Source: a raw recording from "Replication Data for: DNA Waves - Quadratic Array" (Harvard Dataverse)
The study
Cell-free polymer physics; nothing is alive or enzymatically active. Solutions of purified, fluorescently stained DNA are driven by pressure through a microfluidic channel holding a square array of fixed micropillars (pitch about 18 µm). DNA length (1 to about 166 kbp), concentration, buffer and pressure vary between recordings.

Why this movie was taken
It is one condition of that collection: 5 kbp DNA at 422 ng/µL in 5x TE with beta-mercaptoethanol (inferred 3%), nominally 1000 mbar. The same solution was also filmed at 50, 200, 300 and 2000 mbar. Single panel, widefield, 10x, about 1.60 µm/pixel (inferred), mid-array (inferred from the file name). Grey is DNA-bound dye (YOYO-1 per the paper); brightness roughly follows local DNA amount and illumination. Pillars and walls are dark. There are 225 consecutive raw frames, 21.0 ms apart (exposure 19 ms), from 6.15 to 10.86 s of a 38 s recording. When pressure was switched on or off and the flow direction are not recorded. Fluid may pass several pillars between frames, and single molecules are not resolved. Contrast is fixed within this movie (gamma 0.8) and not comparable between movies. The excerpt was not chosen for its content and may be uneventful.

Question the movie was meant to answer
Under this condition, how is DNA fluorescence distributed among the pillars, and does that distribution change over time?

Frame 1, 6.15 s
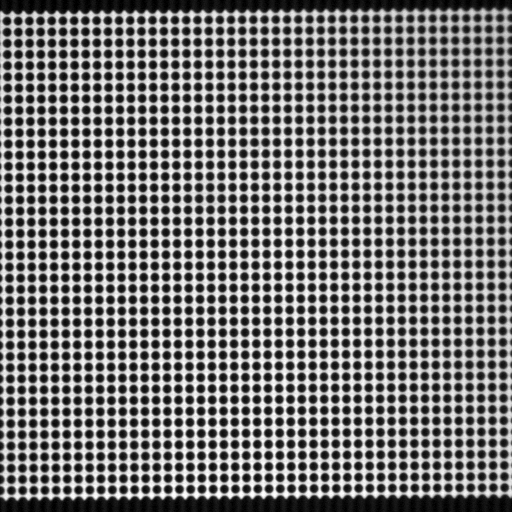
The system is a cell-free solution of purified, dye-stained DNA, pushed by pressure through a square lattice of fixed pillars between two side walls. A 5 kbp duplex has a contour of roughly 1.7 µm and coils to a few tenths of a micrometre, far smaller than the gaps. By my estimate, 422 ng/µL is near or modestly above the concentration where such coils begin to overlap, so entanglement should be weak. Passing pillars shears and stretches the coils. If they are deformed faster than they relax, probably within milliseconds at this length, they store elastic stress that can destabilise the flow. In related work, longer DNA in pillar arrays forms fluctuating zones and travelling waves of uneven concentration. This recording asks whether short DNA does so at a nominal 1000 mbar.

At present the DNA fills the array almost evenly: neighbouring gaps are similarly bright, with no distinct bands, depleted wakes or caps of accumulated DNA around pillars. The DNA signal is slightly weaker toward the right, most noticeably at upper right. That may be uneven illumination or a shallow concentration difference; movement of the pattern would favour DNA. One frame cannot show whether the solution is flowing, because a well-mixed solution looks the same moving or still.

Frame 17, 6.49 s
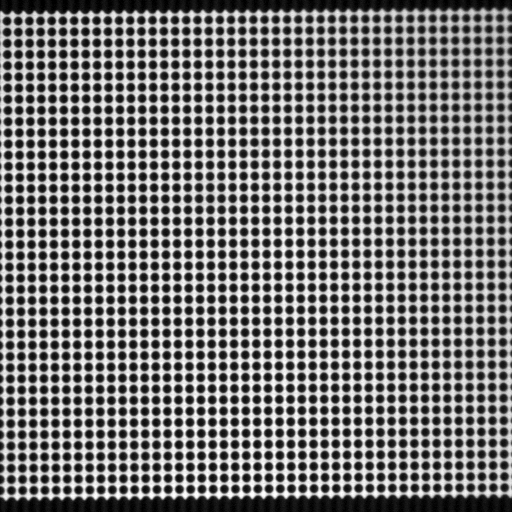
The DNA solution did not visibly reorganise over this third of a second. The gaps stay evenly filled, and no band, depleted wake or travelling front appears even where the frames differ most. Coils this short probably relax within milliseconds, so the interval spans many relaxation times. Any slow build-up of DNA against the pillars would have to be too weak to show here.

The weaker signal toward the right keeps its place and shape. A concentration difference carried along by flow should have shifted, so fixed uneven illumination is now the likelier explanation, although a steady gradient or still fluid would look the same.

The uniformity fits short, weakly entangled DNA flowing without large concentration waves, but also a solution at rest. Fluctuations that pass several pillars within the 19 ms exposure could also be averaged away, so the even signal does not prove that the flow itself is steady.

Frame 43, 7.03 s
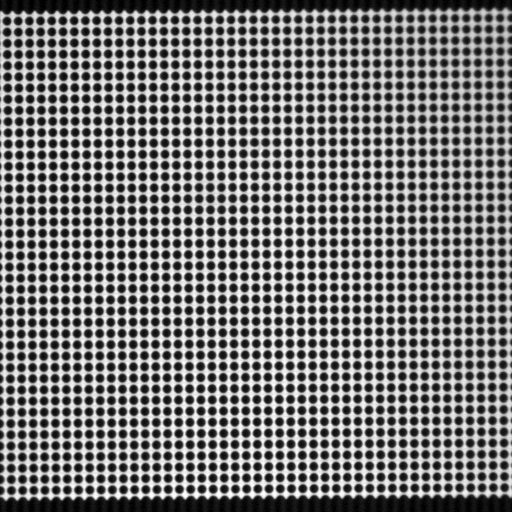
The DNA solution again shows no visible change over this half second. Gaps between pillars stay evenly filled throughout the interval, with no band, depleted wake or front forming or passing through, and the weaker signal toward the right stays in place.

The longer wait adds one point. If the fluid really passes several pillars per frame, the roughly 45 pillar rows in view would have been flushed at least once since the last note. The incoming DNA would then be as evenly mixed as the DNA it replaced, and a right-hand gradient simply drifting with the fluid would have been carried away. That supports uneven illumination, though only if the solution is moving.

The DNA signal also does not visibly fade. Fresh DNA replacing exposed molecules would explain this, but so would slow bleaching in still fluid, so flow remains unproven.

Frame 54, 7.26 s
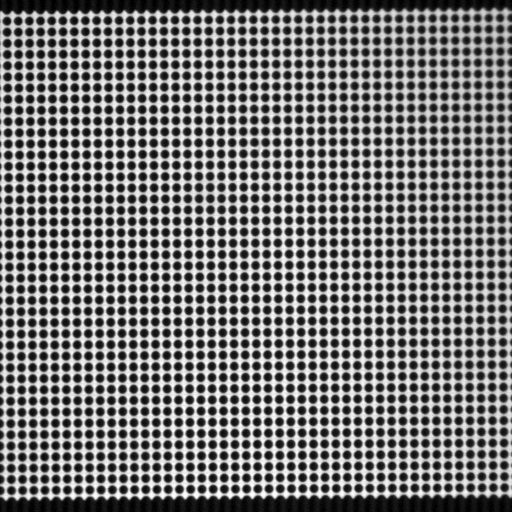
The DNA solution stayed evenly spread over this quarter second. Gaps between pillars keep the same signal, and no band, depleted wake or front forms or crosses the array, even where the frames differ most. The weaker signal toward the right is still in place.

The evenness is unlikely to come from diffusion erasing concentration differences as they form. I estimate that a 5 kbp coil diffuses only about a micrometre in this interval and would need about a minute or more to cross one pillar spacing. Patches spanning several pillars should therefore outlast this interval unless flow stirred them or carried them away. The simpler reading is that these short, weakly entangled molecules are not being sorted into DNA-rich and DNA-poor zones at a detectable level. Differences across the channel depth could still be hidden, because widefield imaging sums the signal through it, and the frames still do not show whether the solution is moving.

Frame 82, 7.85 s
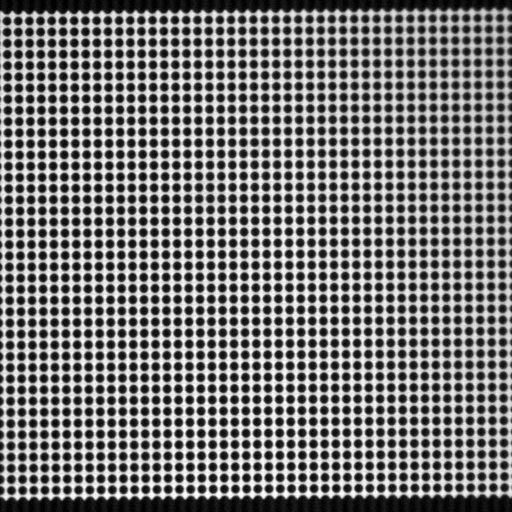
The DNA solution again did not visibly change over these 0.6 s. The gaps between pillars, including those along both side walls, stay evenly filled, and the weaker signal toward the right holds its place. No DNA-rich band or depleted zone forms or passes, so the even state has now lasted about 1.7 s.

A rough estimate suggests why short DNA might stay this uniform even if driven. The openings between neighbouring pillars are only about 4 µm wide, so fluid moving at a few pillars per frame, or a few millimetres per second, would shear the coils there at more than a thousand per second. With relaxation in about a millisecond or a few, coils would be deformed in each opening, but could largely recover during the several milliseconds they take to reach the next pillar. Much longer DNA relaxes far more slowly (1.43 s for 48.5 kbp DNA in related work, PMC10893274) and would stay stretched from pillar to pillar. This remains a guess, because neither flow speed nor stretching is visible here, and still fluid would look the same.

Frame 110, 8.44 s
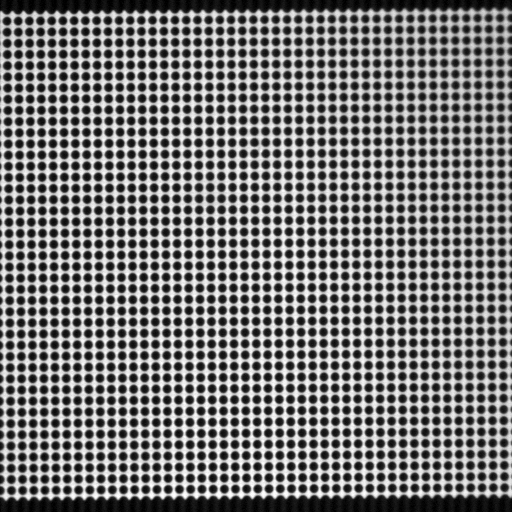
Pressure is driving the DNA solution through the array: near the end of these 0.6 s, a faint DNA-rich thread crosses the field along one lane between pillar rows, about a sixth of the way in from the upper side wall. It lies in the right half of the lane at 8.31 s, fills the left half at 8.34 s and is leaving at 8.36 s, so the fluid there moves leftward at about 18 to 19 mm/s, some 20 pillars per frame. The excess is only a few percent and is smeared by the exposure, so it shows only when frames are compared.

The thread stays within its single lane, as expected if fluid follows nearly straight paths between pillar rows. It could be a small DNA aggregate or a briefly concentrated parcel carried in with the supply; it is not a wave, because the neighbouring lanes do not join it.

Apart from this passage the gaps stay evenly filled, and the weaker signal toward the right stays fixed. A pattern that holds still while fluid crosses the field in about 40 to 50 ms cannot be a patch drifting with the flow; fixed illumination or channel shape is likelier.

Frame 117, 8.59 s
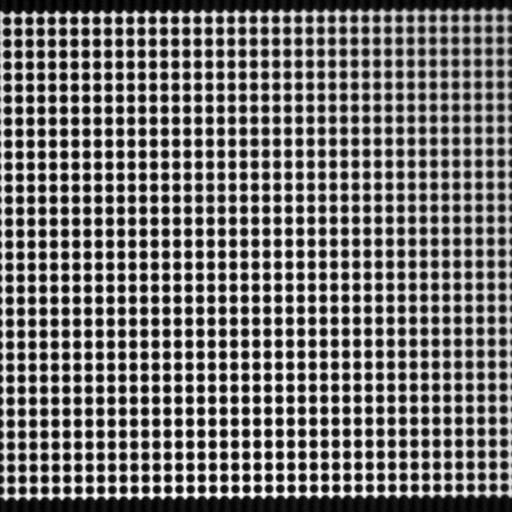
The flowing DNA solution stays evenly spread for most of these 0.15 s, and at the very end a second DNA-rich thread begins to enter. At 8.59 s a faint excess of a few percent appears at the right end of one lane, about a quarter of the way in from the upper side wall. The other gaps stay equally filled, and the weaker signal toward the right is unchanged.

This lane is a few pillar rows away from the one that carried the thread at 8.31 to 8.36 s, so the two are separate parcels rather than one slow object. Both come in from the right, the upstream end given by the first. At the speed of that first thread, fluid crosses the whole field in two or three frames, so a small patch is seen only briefly and as a streak. The even filling of the remaining lanes therefore reflects DNA that is continually replaced by equally mixed solution, not a static pool.

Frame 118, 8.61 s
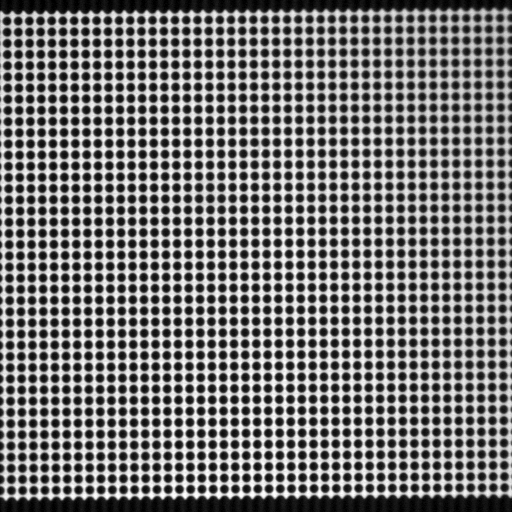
Flow carries the DNA-rich thread deep into the array between these two consecutive frames, 21 ms apart. The excess that had only entered the lane at 8.59 s now stretches over more than half of its length, with a DNA signal up to about 4% above the usual level along its brightest part. The neighbouring lanes hardly change, so the thread stays within a single row of gaps about 18 µm wide.

The camera collects light for 19 of every 21 ms, so a compact body would be drawn out into a long streak at this speed. The streak, roughly 450 µm, is longer than the 300 µm or so that the earlier thread's speed would smear a point, so the body is probably elongated, or spread over depths that move at different speeds. Diffusion plays no part: a 5 kbp coil would move only a few tenths of a micrometre in this time. Elsewhere the gaps stay evenly filled, and the weaker signal toward the right keeps its place.

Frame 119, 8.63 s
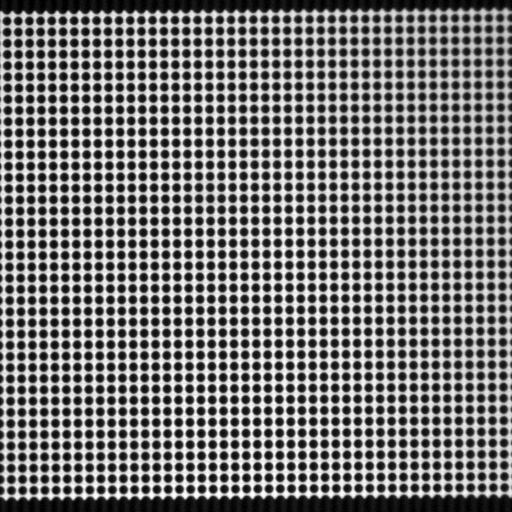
The DNA-rich thread moves on down its lane during these 21 ms, and its rear edge advances by about 200 pixels' worth of array, some 18 pillars, giving a speed near 15 mm/s. It now occupies the left half of the lane. Behind it the same lane carries slightly less DNA than usual, by up to about one percent, so a parcel with excess DNA is followed by a short depleted stretch. The thread may be an aggregate or clump that leaves poorer fluid in its wake, but that is a guess.

A tiny bright speck beside a pillar, near mid-length and above the centre, sits in the same place in both frames, although the thread has just run past in the adjoining lane. A loose particle there would have been carried far downstream, so the speck must be held in place, as a lodged aggregate or a flaw on the pillar. No cap of trapped DNA is visible around it. The other gaps remain evenly filled, and the weaker signal toward the right stays fixed.

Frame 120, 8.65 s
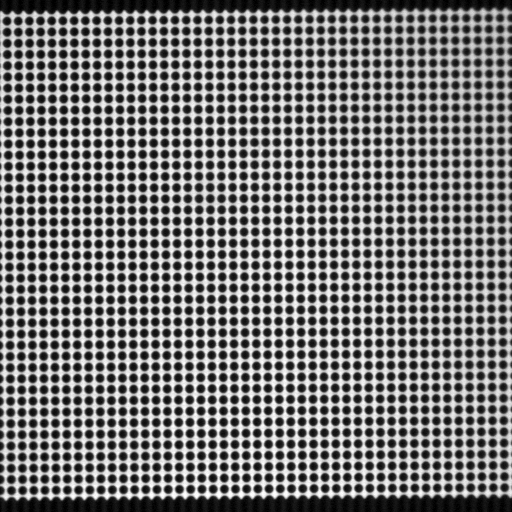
The DNA-rich thread is leaving the field: at 8.65 s only its tail remains, at the left end of the lane, its rear edge having advanced about as far as in the previous 21 ms. The flow along this lane is therefore steady at about 15 mm/s for the three frames that can be compared. The lane stays a few tenths of a percent poorer in DNA behind the thread, while gaps elsewhere are evenly filled.

The thread keeps to one lane across the field. If strong elastic fluctuations were pushing fluid sideways between rows, it should have been spread or switched into neighbouring lanes, as happens in the waves formed by longer DNA. Its straight path argues for a mostly orderly flow here, at least around this lane at this moment.

The tiny bright speck still sits beside its pillar above the centre. With fluid streaming past at such a speed, it is plainly lodged. No extra DNA signal gathers around or trails behind it, so these short coils are not visibly collecting on it.

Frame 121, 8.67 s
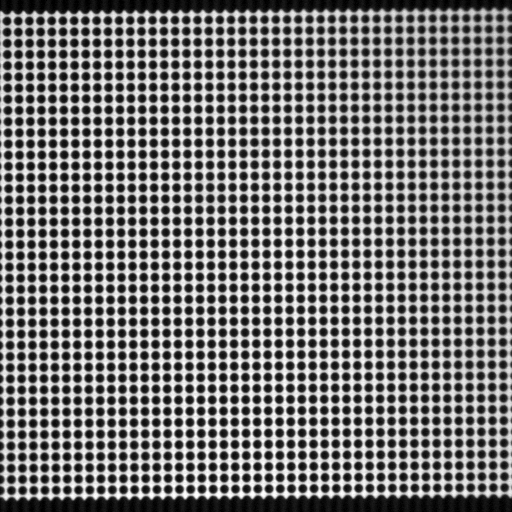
The DNA-rich thread has now left, and the lane it used returns to nearly the usual signal, a few tenths of a percent low over much of its length. The place where frames differ most moved from the upper right at 8.61 s toward the left since then, partly because the thread travelled that way. Nothing follows it, and the gaps elsewhere stay evenly filled.

The number of molecules helps explain the smoothness. At 422 ng/µL I estimate about 80 molecules per cubic micrometre, or more than 100,000 around each pillar if the channel is some 10 µm deep. Random crowding would then change the local signal by well under one percent. A visible thread therefore needs many molecules gathered together, which fits an aggregate or a poorly mixed parcel better than chance crowding of single coils. The faint speck above the centre stays put in the moving solution.

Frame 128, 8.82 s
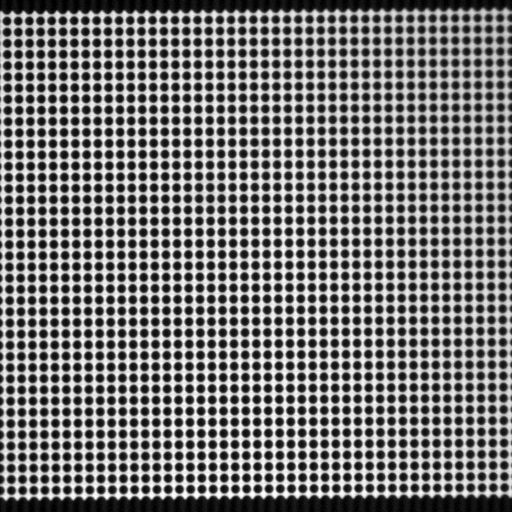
The DNA solution did not visibly change over these 0.15 s. The slight shortfall left behind the DNA-rich thread fades within about the first 50 ms as fresh solution refills the lane, and gaps between the pillars are again evenly filled. The weaker signal toward the right holds its place. The lower left, where the frames differ most, shows no pattern that builds or travels, which points to noise rather than DNA being redistributed.

Refilling by flow is quick: at about 15 mm/s the solution in view is exchanged in some 50 to 60 ms, so the evenness now belongs to molecules that were outside the field when the thread passed. The DNA arriving is thus as well mixed as the DNA it replaces.

The faint speck above the centre remains beside its pillar, drifting at less than roughly 10 µm/s if at all, more than a thousand times slower than the fluid. It is lodged there, and no DNA visibly gathers around it.

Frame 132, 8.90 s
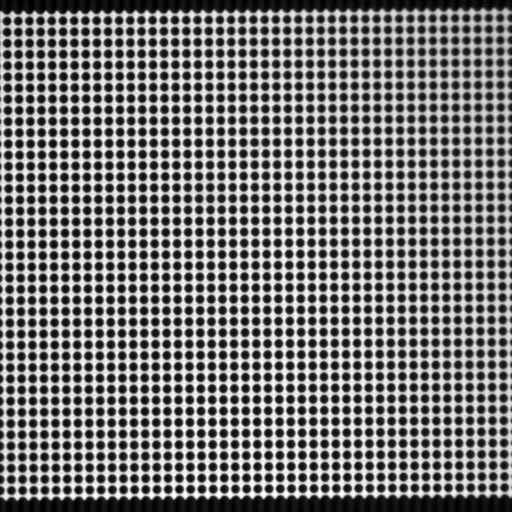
The DNA solution did not visibly change over these 84 ms, time enough for the flow to replace everything in view. Gaps between the pillars stay evenly filled, and the area that differs most, left of centre, shows no DNA-rich patch or streak that lasts or moves from one pillar row to the next. The weaker signal toward the right and the faint speck beside its pillar also stay put.

How flow could separate DNA at all may explain this absence. In theory for entangled polymer solutions, stress is coupled to concentration: uneven stress drives polymer relative to its solvent and can make a small excess grow (PMC6473764). That feedback needs chains that stay stretched and overlap strongly. Coils of 5 kbp near overlap probably entangle too weakly, so small excesses would not grow much even though the solution is driven. This remains a guess, because stretching is not visible here.

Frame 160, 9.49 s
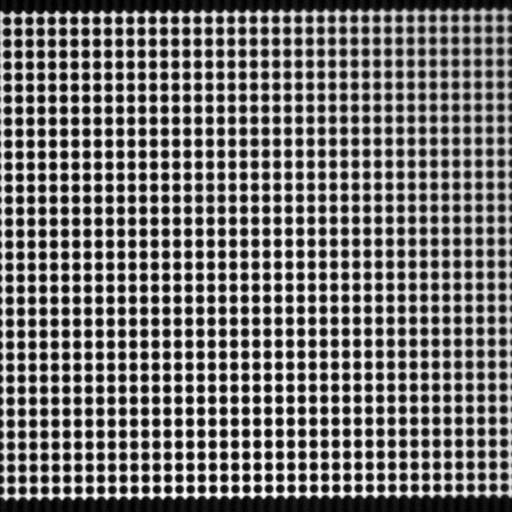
The DNA solution did not visibly change over these 0.6 s. Apart from the two brief threads seen earlier, the even state now spans about 3.3 s. Gaps between the pillars stay equally filled. No DNA-rich band, streak or depleted wake forms, including left of centre where the frames differ most, and the weaker signal toward the right stays fixed.

The buffer probably favours this outcome. Salt in 5x TE screens the charges along the DNA backbone, so coils should swell less and overlap less than in a more dilute buffer, leaving weaker entanglement to drive any sorting. Two things can account for the lack of fading. In other DNA imaging, beta-mercaptoethanol slows dye bleaching and light-induced strand breakage, and at the speed of the earlier threads each molecule is in view for only about a twentieth of a second before fresh DNA replaces it. The flow alone is probably enough to keep the signal constant.

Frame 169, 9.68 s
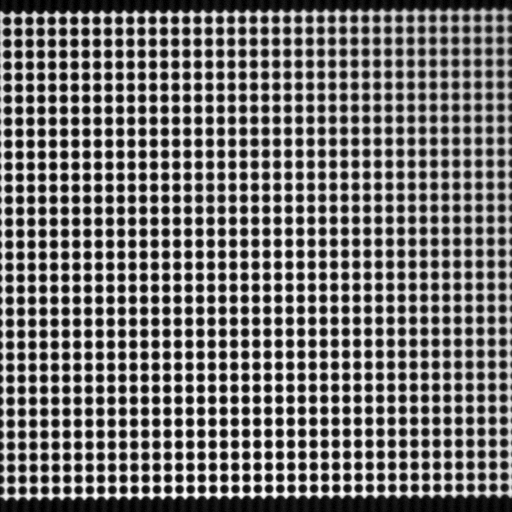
The DNA solution did not visibly change over these 0.19 s, so apart from the two brief threads the even state has now lasted about 3.5 s. The area that differs most, right of centre, overlaps the edge of the weaker-signal zone. That edge neither advances nor retreats although the fluid has crossed the field several times, and no DNA-rich patch, streak or wake appears among the pillars there, so the differences are no more than noise.

The DNA may still be unevenly spread on a scale these frames cannot resolve. Coils in solution generally avoid the layer next to a solid surface, because a wall restricts their shapes, and flow can widen that layer (both effects are discussed for similar pillar arrays in PMC9611613). For 5 kbp DNA at rest I would expect it to be only a few tenths of a micrometre thick, less than one pixel and lost in the blurred pillar edges. The evenness therefore rules out visible sorting between gaps, but not thin depleted layers around each pillar.

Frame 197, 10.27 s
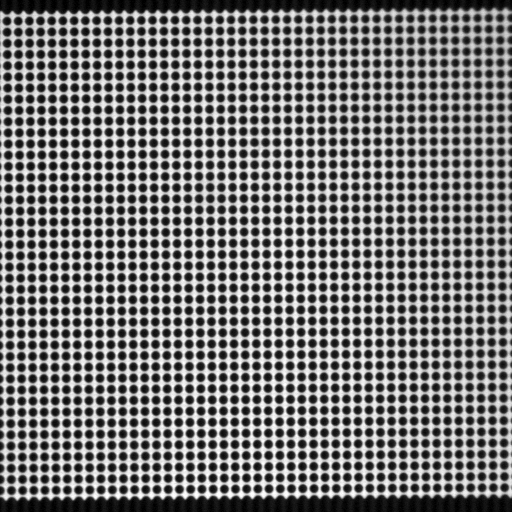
The DNA solution did not visibly change over these 0.6 s, so apart from the two brief threads the even state extends to about 4.1 s. Gaps between the pillars stay equally filled. In the left part of the array, where the frames differ most, no DNA-rich patch, streak or wake lasts or moves between pillar rows. The weaker signal toward the right and the faint speck beside its pillar also stay put.

This steadiness bears on whether the drive changed. Widefield signal sums DNA through the channel depth, so in soft silicone, the material of related devices (PMC10893274), switching a nominal 1000 mbar on or off could swell or relax the channel and change the signal across many gaps together. No such step appears, and the overall signal has held to about a tenth of a percent. The solution was flowing at 8.3 to 8.7 s, so it was probably driven at the same pressure throughout, though a rigid channel or a small swelling would hide a switch.

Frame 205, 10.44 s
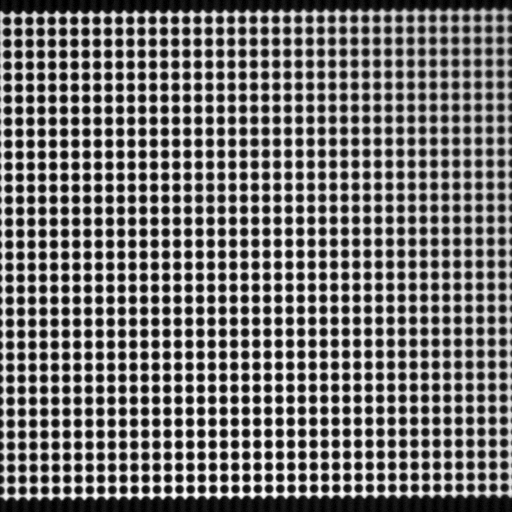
The DNA solution did not visibly change over these 0.17 s, so apart from the two brief threads the even state extends to about 4.3 s. Gaps between the pillars stay equally filled. In the left part of the array, where the frames differ most, no DNA-rich patch, streak or wake persists or moves from row to row. The weaker signal toward the right also stays fixed.

Inertia is unlikely to disturb this solution. At the 15 mm/s or so shown by the thread at 8.6 s, I estimate a Reynolds number below about 0.1 in the 4 µm openings, so any instability would have to come from elastic stress in the DNA. The coils pass one pillar roughly every millisecond and are sheared at several thousand per second in the openings, so with relaxation in a millisecond or a few they are probably stretched appreciably. Their Deborah number is only around one, however, while 48.5 kbp DNA at this speed would reach about a thousand, given its measured relaxation time of 1.43 s (PMC10893274). That gap probably explains why no waves appear here.

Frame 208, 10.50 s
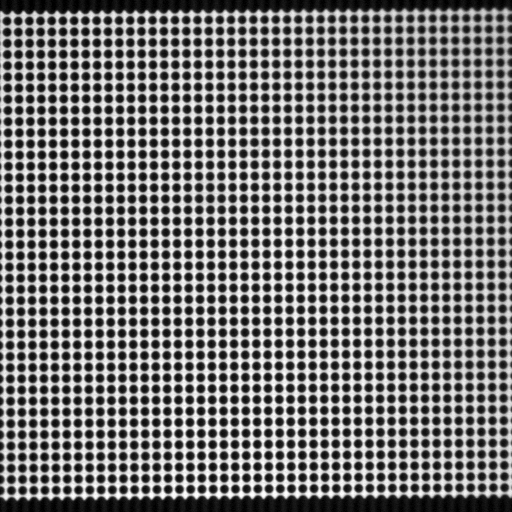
The DNA solution did not visibly change over these 63 ms, so apart from the two brief threads the even state extends to nearly 4.4 s. Gaps between the pillars stay equally filled, and the area that differs most, around and just right of mid-array, shows no DNA-rich patch, streak or wake that persists or moves between rows. The weaker signal toward the right and the faint mark above the centre also stay put.

Flow only rearranges the fluid it carries, so even a fluctuating flow leaves a uniformly mixed solution uniform unless something makes DNA migrate relative to its solvent. The evenness therefore argues against visible sorting of DNA, but not by itself against elastic fluctuations in the flow. The better evidence for orderly flow is the threads at 8.3 and 8.6 s, which each ran straight along one lane; two passages sample only two lanes for a few frames, so fluctuations elsewhere or at other times remain possible.

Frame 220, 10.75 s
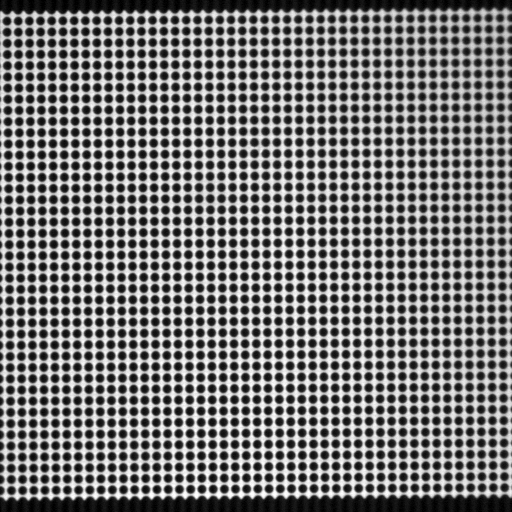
The DNA solution did not visibly change over these 0.25 s, so apart from the two brief threads the even state extends to 4.6 s. Gaps between the pillars stay equally filled. Below and right of centre, where the frames differ most, no DNA-rich patch, streak or wake persists or moves between rows, and the weaker signal toward the right stays fixed.

The faint speck above the centre has held its place for about 2 s, well within one pixel. The solution was streaming past it at 8.6 s, so the speck is lodged or part of the pillar, and whatever it is, it resists the drag of a flow near 15 mm/s. The absence of any growing bright cap around it suggests that short coils do not snag on such an obstacle, whereas long molecules could hook around it.

For this stretch, then, 5 kbp DNA shows one nearly uniform distribution under flow. Weak overlap and fast relaxation probably explain the lack of visible sorting.

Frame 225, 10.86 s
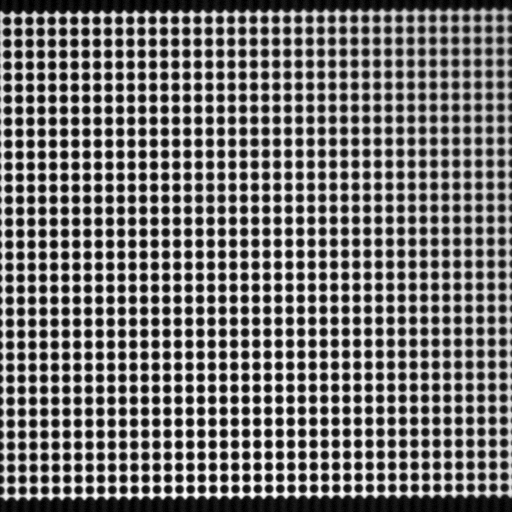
The DNA solution did not visibly change over these last 0.1 s. Gaps between the pillars stay equally filled. In the left part of the array, where the frames differ most, no DNA-rich patch, streak or wake persists or moves between rows, and the weaker signal toward the right stays fixed.

For the question asked, then, flowing 5 kbp DNA is spread almost uniformly among the pillars, apart from fixed shading that is probably optical. Against this even background two faint DNA-rich threads crossed single lanes at 8.3 and 8.6 s. Averaged over many gaps, the signal also drifted during the 4.7 s by about 0.1 to 0.3% in broad bands running along the flow: lanes toward both side walls gained a little and some mid-channel lanes lost a little. That alignment suggests slightly different DNA content arriving in different lanes rather than a change in illumination, though an effect this small is not certain.

The likeliest reason for so little contrast is that short, weakly overlapping coils relax about as fast as they pass from pillar to pillar, so they feed little of the stress-driven sorting seen with longer DNA. The 2000 mbar recording would test whether stronger driving brings it on.

